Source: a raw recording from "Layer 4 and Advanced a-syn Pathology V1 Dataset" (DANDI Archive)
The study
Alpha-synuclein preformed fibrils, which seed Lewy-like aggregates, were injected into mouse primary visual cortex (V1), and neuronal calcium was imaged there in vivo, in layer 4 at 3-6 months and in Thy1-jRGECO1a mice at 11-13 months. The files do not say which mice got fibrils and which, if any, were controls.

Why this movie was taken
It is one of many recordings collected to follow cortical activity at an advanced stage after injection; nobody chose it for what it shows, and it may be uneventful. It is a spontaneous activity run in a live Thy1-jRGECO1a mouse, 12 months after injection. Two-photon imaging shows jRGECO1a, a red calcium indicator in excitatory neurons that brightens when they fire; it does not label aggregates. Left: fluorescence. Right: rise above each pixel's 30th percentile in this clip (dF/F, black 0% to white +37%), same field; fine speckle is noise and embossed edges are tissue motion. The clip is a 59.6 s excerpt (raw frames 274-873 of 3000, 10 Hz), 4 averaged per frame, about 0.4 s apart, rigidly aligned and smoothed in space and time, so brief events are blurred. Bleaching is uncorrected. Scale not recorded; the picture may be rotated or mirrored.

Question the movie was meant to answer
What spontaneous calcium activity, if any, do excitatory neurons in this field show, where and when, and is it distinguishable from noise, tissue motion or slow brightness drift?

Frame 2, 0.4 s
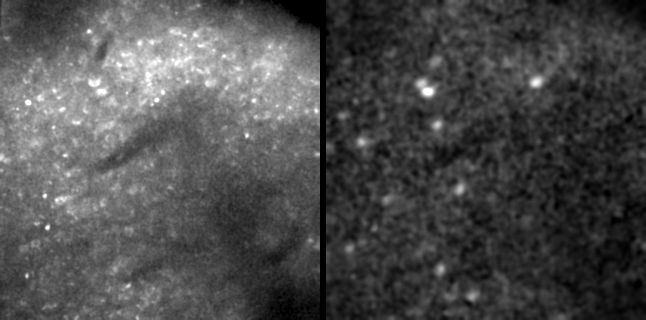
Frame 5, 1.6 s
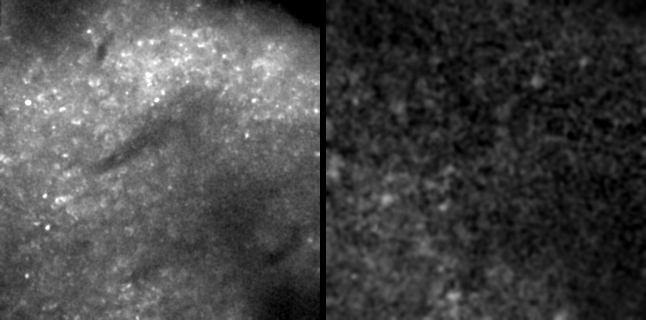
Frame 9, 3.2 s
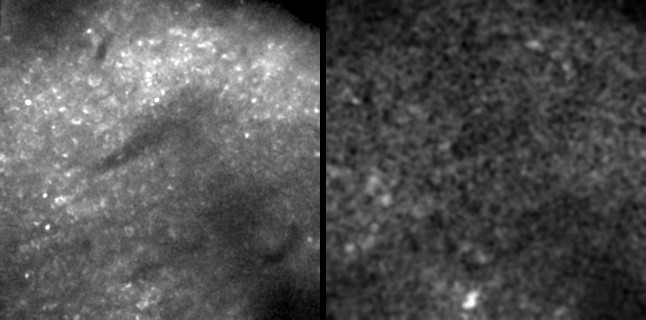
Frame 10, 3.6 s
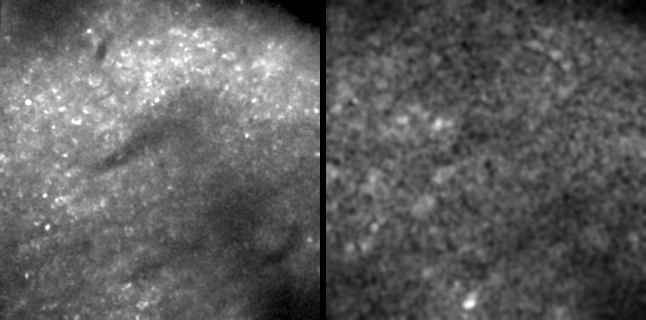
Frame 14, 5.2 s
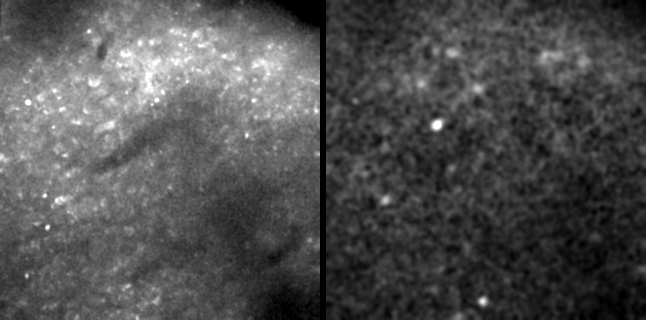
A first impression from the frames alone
Four sites from the opening burst appear to light together again, weakly, 49 s later. Seen: at 49.2 s, with neuropil near its floor, a constellation of small soma-sized spots is lit. By eye, at least four match sites of the 0.4 s burst to well under a cell width: one of the upper-left pair, the vessel-side cell, the cell below the vessel and a lower-field cell. Other 0.4 s members, such as the strong cell across the field, do not return, and new sites join. The notes mention only a cell beside the curved vessel at this time. Inference: part of a spontaneously co-active group was replayed at low amplitude, which the dim background made visible. Alternative: these are simply the brightest or most often active cells, or structures that protrude above the fixed baseline at one focal depth. Several are also active singly (about 4-5 s, 23 s, 29 s and 54 s), so chance overlap must be tested.

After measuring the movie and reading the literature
Four cells flicker together twice, perhaps by chance
Four of the cells that flashed together at the start of a one-minute recording of mouse visual cortex brightened again about 49 seconds later, three of them more weakly, but this match is not reliably better than chance once all other moments are considered.

Against the replay claim first: with sites chosen independently of both events, and any later moment allowed, the overlap is not significant in 9 of 9 settings (P 0.13-1.0). Over all pairs of moments a match this good turns up in a third of shuffles. Outside the two events, the four cells never light three at a time. The proper tests, on 3000 raw frames and with a true depth match, could not be run.

What is seen is real. Four of four named sites brighten at 0.4-0.8 s and again near 49.2 s, with z of 4 to 12. The second rise is in absolute fluorescence while the surround stays low. Three of the four are weaker the second time, but the lower-field cell is not. That cell also starts earlier and fires again soon after, so strict coincidence covers three cells. They are 4 of the 8-11 opening-burst sites under most independent selections and 3 of 7-8 in others; the strongest far cell and several others stay silent, and at least five new sites join.

Could processing have produced it? Averaging four frames, then smoothing in time, blurs order below about a second and can make separate events look simultaneous; it cannot light four named cells. The fixed percentile baseline and the dark background at frame 124 make weak spots conspicuous, and the excerpt begins at the opening burst, so its onset is cut. Low-neuropil and offset-matched frames do not reproduce the pattern, although frames 25-27 partly do. Centroid differences of 2-3 px at three sites lie near measurement error, so cell identity is likely rather than proven.

Evidence for a group remains. At this chosen moment the overlap beats rate-preserving chance (P 0.004-0.007; 0.0003-0.13 with independent sites). Traces correlate outside the events (mean r 0.19, P 0.008), but this depends on which cell is dropped (P 0.002-0.12), and the cells were picked afterwards. They are more active than most, at the 73rd-96th percentile, though not all among the busiest. Weak shared drive is possible; its cause is untested.

The constellation cannot be sought in the other movies. Repeated patterns in general exceeded chance in 1 of 5, were borderline in 1 and at chance in 3, with little lateral motion.

The record holds no results and no paper was found. Recurring V1 ensembles are established (PMC8376248), so even the stronger reading adds nothing new. Nothing follows about fibrils. Verdict: co-brightening of four cells confirmed; replay unproven.

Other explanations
1. Partial reactivation of a co-active group (about 20%). For: fixed-window enrichment and trace correlation, mainly A-C (0.33) and A-D (0.42). Against: no family-wise significance, no excess joint events elsewhere, B unrelated to A and C (r -0.06, 0.05).
2. Focus, offset or fixed-baseline artefact (about 4%). For: contrast index is raised at frames 122-127 (z 0.9-2.7); neuropil is at its floor; static-structure-matched frames 25-27 show summed z 5.8-11.9. Against: 16 other floor frames give mean z -0.5 to 1.0; 20 offset-matched frames give mean summed z 1.8 (maximum 11.9) against 19.2; 9 of 12 static-matched frames show negative sums. True depth is not measurable here.
3. Noise (about 1%): z 4-9 at four named sites over 2-3 frames, though temporal smoothing spreads single frames.
4. Fibril-related hypersynchrony: untestable, injection status not recorded.

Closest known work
Nearest: PMC8376248 (opened). Spontaneous two-photon ensembles in mouse V1 layer 2/3, frames compared by Jaccard similarity, recurrence above shuffles, about half stable across days. Same: area, method, recurring co-active cells. Differs: GCaMP6, 5-minute sessions, no fibrils. Nothing is left as new here except the preparation (aged jRGECO1a mouse in a fibril study), whose effect is untested.
PMC8643497 (opened): PFF-seeded mice, somatosensory cortex; more spontaneous activity, higher pairwise correlation during whisking but not when stationary. Differs: striatal injection, GCaMP6s, controls; no replay in passages read.
PMC6181368 (opened): Thy1-jRGECO1a V1 imaging, half-decay 110-180 ms; no ensembles in passages read.
PMC4338011 (opened): V1 spontaneous correlations rise under anaesthesia; synthetic dye.
PMC11785254 (opened): altered spike coherence in sensorimotor cortex after PFFs; not V1 imaging.

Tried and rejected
- Needed tests run: rate-preserving shifts at a fixed window (enriched), at any window and over all pairs (not significant with independent sites), leave-event-out co-activity (no excess), offset/floor matching (does not reproduce it).
- Needed tests not possible: the 3000-frame repeat, true focal-depth match, behaviour, injection status.
- 6 of 11 members shared, P 0.001: sites had been chosen on maps including the events; not kept with independent sites.
- Whole-map correlation of frames 2/3 with 124: 0.046/0.035, 93rd/87th percentile of distant pairs.
- More similar frame pairs than shuffles in this movie (54 against 18; 33 against 11 with spaced sites): real excess but not specific to this pair.
- Nonrigid shift: none.
- Duty computed with the events included (9-13.5%) overstated activity; replaced by a check.
- First other-movie run printed nothing; rerun as a check.

